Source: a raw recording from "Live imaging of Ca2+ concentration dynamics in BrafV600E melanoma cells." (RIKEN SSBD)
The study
The authors ask what triggers Ca2+ transients in mouse tumour cells, used as a proxy for prostaglandin E2 secretion. They use intravital imaging of tumours, cultured melanoma cells and whole-mouse bioluminescence.

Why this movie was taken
It is one of a set of 3-minute recordings of parental or Tbxa2r-knockout cells, taken in sequence in six dishes as medium and then thromboxane receptor agonists were added. Here serum-starved parental BrafV600E cells expressing GCaMP6s have 100 nM I-BOP, a thromboxane A2 receptor agonist. Addition time is not recorded (inferred: around the start). The same dish earlier had medium only (8 min before) and 10 nM I-BOP (4 min before), with no recorded washout. Wide-field, 40x; 19 frames about 10 s apart, 4 s exposure, 0 to 180 s; 0.568 µm per pixel. Left: GCaMP6s in grey, brighter when cytosolic Ca2+ rises. Right: dF/F of the same field, black (0) through red and yellow to white (1 or more), relative to each pixel's 20th percentile. Field-wide changes were subtracted; movement and focus shifts also show, and a rise lasting the whole movie does not. Images are binned and smoothed; events shorter than the frame interval may be blurred or missed.

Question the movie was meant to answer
Does cytosolic Ca2+ change in parental cells in the presence of 100 nM I-BOP, and if so in which cells and when?

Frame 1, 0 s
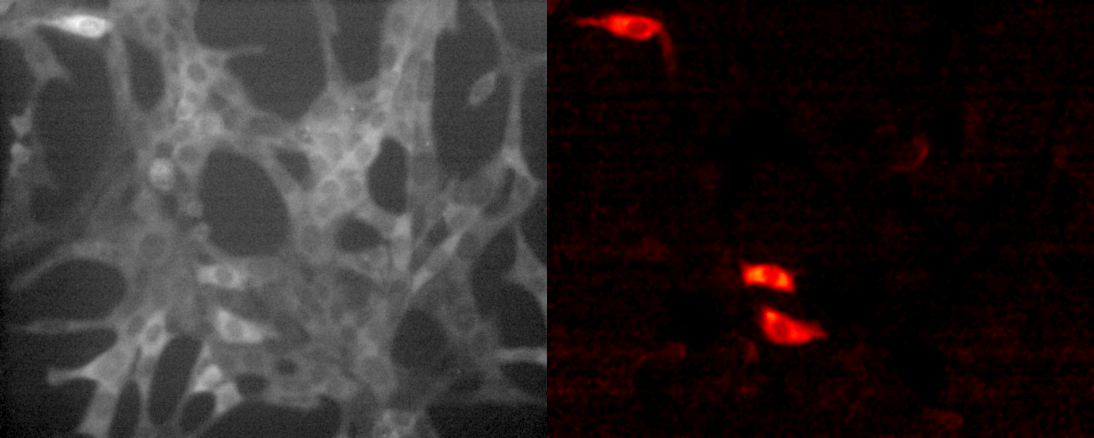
These parental BrafV600E melanoma cells form a branched, nearly confluent network, their spindle and polygonal bodies packed together around bare gaps. GCaMP6s reports free Ca2+ mainly in the cytoplasm, and many nuclei appear as darker discs because the sensor is largely excluded from them. In other cells the thromboxane A2 receptor, which binds I-BOP, couples through Gq to phospholipase C, whose IP3 releases Ca2+ from the endoplasmic reticulum (PMC13039517); pumps then clear it within seconds to minutes. In kidney epithelial cells such a Ca2+ transient triggers prostaglandin E2 discharge, with ERK activity modulating it (PMC10945702), which probably explains the use of transients as a proxy for secretion. I-BOP tests whether these cells can use that receptor.

At this moment, most of the population is near its own low Ca2+ level, but three cells are clearly elevated: two near neighbours in the lower network and an elongated cell at the upper edge, where the signal fills the cell body and extends into a process. Their raw GCaMP6s is also bright, and dF/F of roughly a half means Ca2+ will be lower in them at some later time. I-BOP may have triggered these rises, but carry-over from 10 nM or spontaneous activity could too: cells in this same field also fired in the medium-only recording 8 min earlier. The faint arc in the denser cluster could be a weak rise in one cell, too dim to count.

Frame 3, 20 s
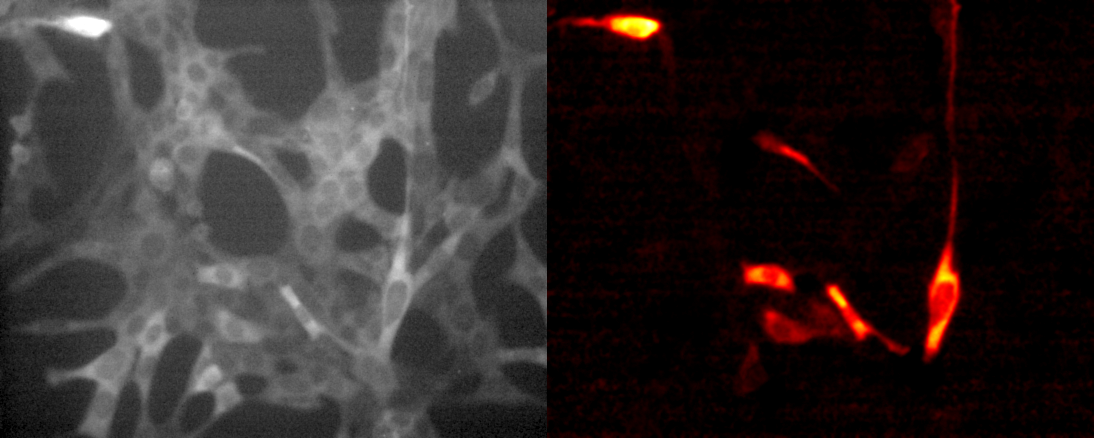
Ca²⁺ signalling is spreading to more cells, but each cell fires on its own schedule. By 10 s a slender cell in the lower network has switched on along its body and thin process. A larger spindle cell beside it, only faint then, is strongly elevated by 20 s, including a long process reaching the upper edge, and a thin cell bordering the central gap follows. Rises within one or two frames fit IP3-driven store release, though Ca²⁺ entry could contribute.

The upper-edge cell climbs further by 10 s and stays high. Its descending strand fades meanwhile, so that may belong to another cell. Of the first pair, the lower cell is clearing Ca²⁺ while the upper stays elevated.

Many cells lying between responders remain quiet, arguing against a simple wave. Cells probably differ in receptor level or store readiness. The slender cell's process ends near the spindle cell, so local transmission is possible but unproven. The new onsets are compatible with I-BOP, but spontaneous firing remains possible.

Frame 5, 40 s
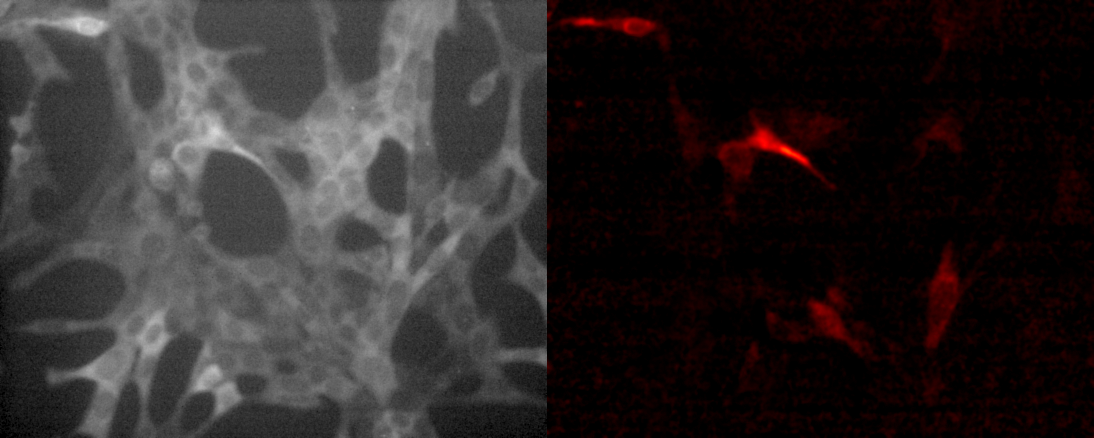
Ca²⁺ clearance now dominates, as the first responders shut down on different schedules while activity shifts to the cells around the central gap. The upper cell of the original pair falls to about 40% of its peak by 30 s and reaches baseline by 40 s, some 10 s behind the lower one. The upper-edge cell drops most between 20 and 30 s, then declines more slowly. The spindle cell is still high at 30 s, then falls most of the way, process included, by 40 s. GCaMP6s-type sensors lose their signal at 1 to 5 per second at room temperature (PMC5138832), so falls over 10 s frames should reflect Ca²⁺ itself rather than the sensor. SERCA and plasma-membrane pumps likely outpace dwindling IP3-driven release, although I-BOP presumably remains in the dish.

The thin cell beside the gap goes the other way: its process led at 20 s, and its body has since joined. By 40 s a rounded neighbour and adjoining cells show weak rises, compatible with local spread, although blur from the bright cell could contribute. A broader cell beside the slender one, faintly raised since 10 s, dips at 30 s and reaches its modest maximum as the slender cell fades. The lower stretch of the strand below the upper-edge cell brightens slightly while that cell falls, which suggests it belongs to another cell.

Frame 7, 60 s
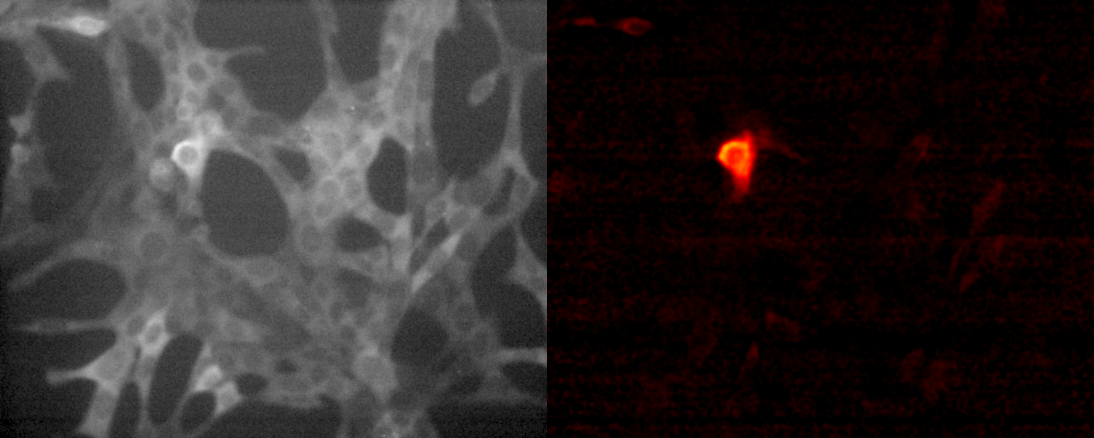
Ca²⁺ activity has narrowed to essentially one strong responder, the rounded cell at the edge of the central gap. Its rise is now clearly its own: GCaMP6s climbs from weak at 40 s to moderate at 50 s and intense at 60 s while the adjoining thin cell fades, so blur cannot explain it. The signal forms a cytoplasmic ring around a dimmer nucleus and fills the cell's short tail. This build-up over about 20 s could reflect gradually recruited IP3 receptors or Ca²⁺ entry.

The staggered handover between touching cells looks like IP3 or Ca²⁺ passing through gap junctions, or a released messenger such as ATP. However, this same rounded cell fired just as strongly in the medium-only recording 8 min earlier, while the thin cell stayed quiet. It therefore needs neither I-BOP nor its neighbour to fire, which makes chance timing a serious alternative here.

Elsewhere clearance is nearly complete: the spindle cell and the broader lower cell are near baseline by 50 s, the descending strand by 60 s, and the upper-edge cell keeps declining slowly. No synchronous population response has appeared.

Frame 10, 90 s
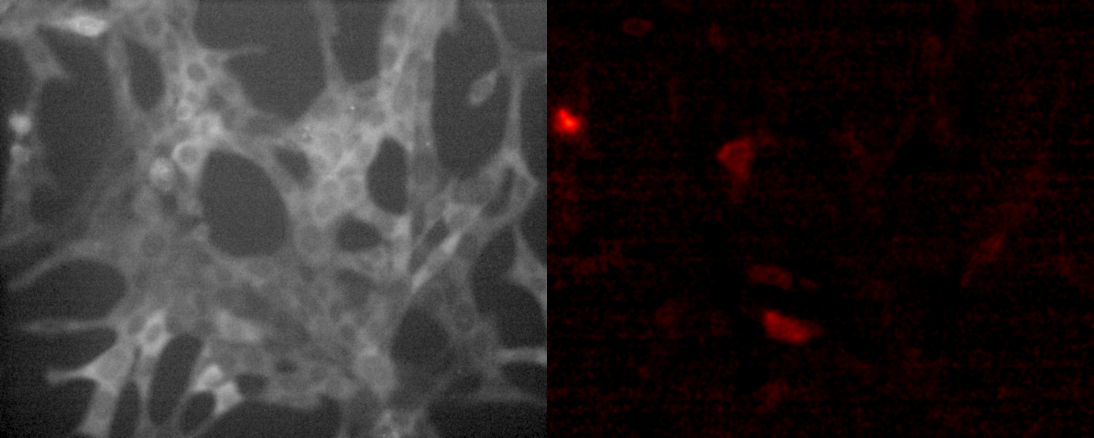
The rounded cell by the central gap completes its transient: Ca²⁺ peaks at 70 s, falls clearly by 80 s and is mostly cleared by 90 s. A rise of about 30 s followed by faster recovery suggests that release terminated, probably through IP3-receptor inhibition or falling IP3, letting SERCA and plasma-membrane pumps win. No touching neighbour takes over, so the earlier sequence did not become a travelling wave.

Instead, the lower cell of the original pair fires again. It lingers just above baseline at 60 s, climbs through 80 s and is higher still at 90 s, at about 40% of the dF/F it had at 0 s. The upper cell of the pair begins a weaker second rise at 90 s. Renewed firing about a minute after clearance means these stores had refilled at least partly and the cells were not fully desensitised. Quiet cells separate the pair from the rounded cell, favouring the pair's own timing over direct contact spread; a diffusing messenger remains possible.

The compact signal at the far left edge is probably a loose cell or debris drifting into focus, since its haze crosses bare space and sharpens as it moves, so it should not be counted as a Ca²⁺ response.

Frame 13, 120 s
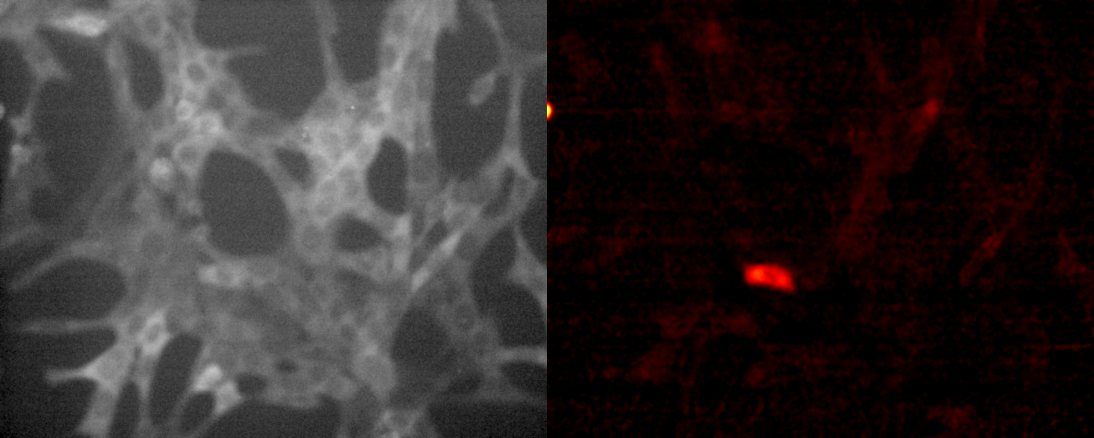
Ca²⁺ activity passes from the lower to the upper cell of the original pair, and the upper cell becomes the only strong responder. The lower cell clears its Ca²⁺ from 100 s and is near baseline by 110 s. The upper cell, faint at 90 s, climbs at every frame and by 120 s reaches about three quarters of its first peak, with GCaMP6s visibly brighter throughout its body. Its ramp of about 30 s is much slower than the spindle cell's onset, perhaps reflecting a gradual build-up of IP3 or sustained Ca²⁺ entry rather than one abrupt store discharge.

Both cells are therefore repeat responders, and each second rise is smaller than its first, as partial store refilling or waning receptor drive might produce. The two rises overlapped, and a quiet strip lies between the cells, so a delayed messenger or independent timing are both possible. The rounded cell is close to baseline by 100 s.

At 120 s, a narrow cell where the dense cluster meets the strand toward the upper edge begins a weak rise of its own. The broader faint increase around it is not evidence of Ca²⁺, because the whole field, cell-free gaps included, brightens by a similar fraction. Most cells remain quiet, so I-BOP's continued presence is not producing a uniform response.

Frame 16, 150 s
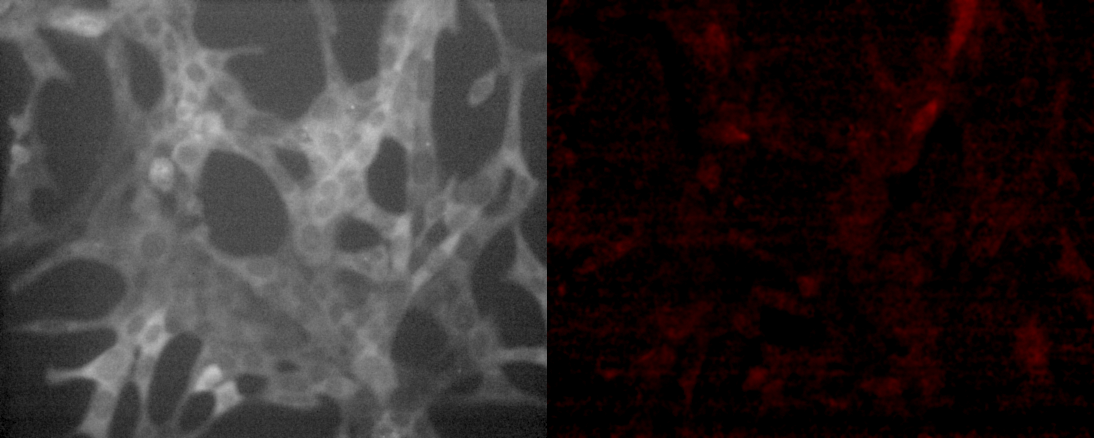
The upper cell of the original pair shuts its second Ca²⁺ signal down abruptly: it holds its peak through 130 s, drops to a weak remnant by 140 s and is at baseline by 150 s. A rise of about 30 s followed by a fall largely within one frame interval suggests that release or entry stopped sharply, letting pumps clear the Ca²⁺ already inside. Its first transient ended in a similar way, with a plateau to 20 s and then a fall over one to two frames, so an abrupt ending may be characteristic of this cell. Only a faint patch appears beside it at 150 s, so no strong handover follows.

Activity now lies in the strand between the dense cluster and the upper edge. The narrow cell at their junction strengthens by 130 s and weakens by 150 s, while the strand nearer the upper edge rises by 140 s and stays elevated. This could be spread along touching cells or separate weak responses. The cluster's faint increase continues, but the cell-free gaps brighten with it, so it still gives no evidence of a shared Ca²⁺ rise.

The left-edge object leaves by 140 s, supporting its exclusion.

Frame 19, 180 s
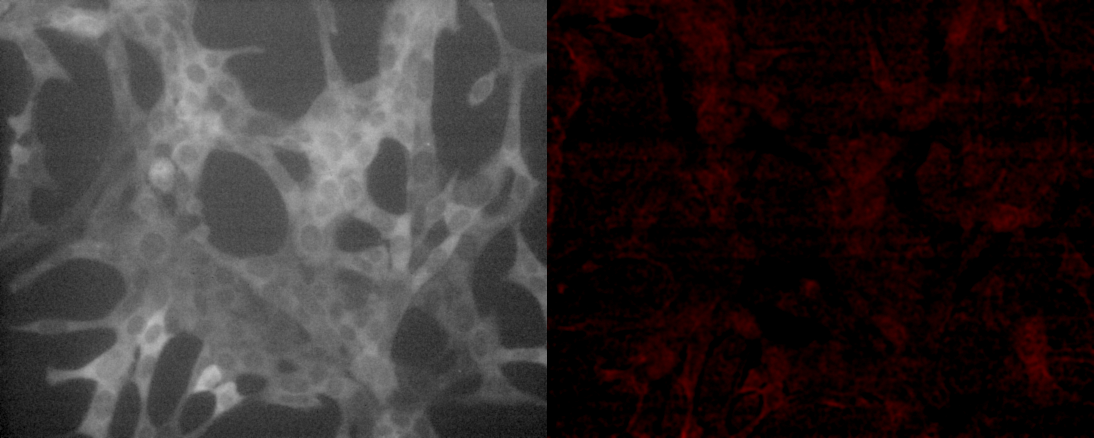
The population settles close to baseline, with Ca²⁺ clearance outpacing any new release. The narrow cell at the junction continues to fade and is barely distinguishable by 170 s. The strand toward the upper edge stays elevated through 160 s, then falls by 170 s and is only faint at 180 s. It outlasts the narrow cell, so weak spread upward between touching cells is possible, but no further cell takes over.

The dense cluster's faint increase dips at 160 s and returns by 180 s in step with the brightness of the whole field, gaps included, so it is not a Ca²⁺ response; the thin outlines elsewhere suggest slight cell movement. A small cell to the right brightens weakly from 170 s, too little to count.

Over three minutes with I-BOP present, a minority of cells fired staggered transients, the original pair firing twice. Most of this activity fell within the first 40 s. Receptor desensitisation, known for the human receptor in other cells (PMC2680961), or IP3 breakdown could explain the decline. In the medium-only recording of this field, at least five cells also fired and without such an early burst, so only the early excess is a candidate I-BOP effect, and disturbance from adding the drug could produce it too.

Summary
The melanoma cells kept cytosolic Ca²⁺ low and fired staggered, individual transients, probably by IP3-driven store release with pumps clearing afterward. At 0 s the upper-edge cell and a pair below the central gap were already elevated. A slender cell, a spindle cell and the thin cell bordering the gap joined by 20 s. Most of these were clearing by 40 s, as activity passed to the rounded cell touching the thin one, which peaked at 70 s. The pair then fired again, the lower cell to a weak maximum at 90 s and the upper to a stronger one at 120 to 130 s, both below their first levels. Weaker activity in a narrow cell and the strand near the dense cluster followed from about 120 s and faded by 180 s.

About two thirds of the active cell area over the whole movie fell within the first 40 s. The broad faint signal in the cluster from 120 s follows a brightening of the whole field, cell-free gaps included, and is not evidence of Ca²⁺.

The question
Partly. Cytosolic Ca²⁺ does change in parental cells while 100 nM I-BOP is present, but in a minority and without synchrony. The 0 s frame shows the upper-edge cell and the pair; 10 to 40 s the slender, spindle and thin cells; 60 to 70 s the rounded cell; 80 to 90 s the lower pair cell again; 120 to 130 s the upper pair cell again. Most cells stay quiet.

The movie does not show that I-BOP caused this. In the medium-only recording of the same field, at least five cells fired, including the same rounded cell at similar strength. After 40 s the active area with I-BOP is no larger than in medium alone; in the first 40 s it is about four times larger. The other two parental dishes given 100 nM I-BOP are also most active early, one strongly and one weakly. An early agonist response fits, but so does disturbance from adding the drug, and 10 nM may have carried over or desensitised the receptor. Addition time, the 10 nM step and knockout dishes are still needed.

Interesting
1. The pair refired in the same order, lower cell clearing before the upper. The delay between their falls grew from under 10 s to about 35 s, so the cells recur at different intervals, roughly 80 and 110 s. That argues against tight coupling and suits separate slow oscillators or the random Ca²⁺ spiking described in other cells (PMC2917103). I am confident of the repeat; two cycles cannot settle the rest. Longer, faster recordings with gap-junction blockers or apyrase would test it.

2. The thin cell seemed to hand activity to the touching rounded cell (40 to 70 s), but the rounded cell also fired in medium only while the thin cell stayed quiet. IP3, Ca²⁺ or ATP might still pass between contacts, but confidence is low, since this cell fires by itself. Ca²⁺ uncaging in the thin cell, with and without those blockers, would test transfer.

3. The upper pair cell's second rise ramped for about 30 s, yet mostly collapsed between 130 and 140 s, and its first transient also ended sharply. This could mean slow Ca²⁺ entry or IP3 build-up ending abruptly. I am fairly confident of the shape, though not the mechanism. Ca²⁺-free medium, phospholipase C inhibition and subsecond imaging would separate these.

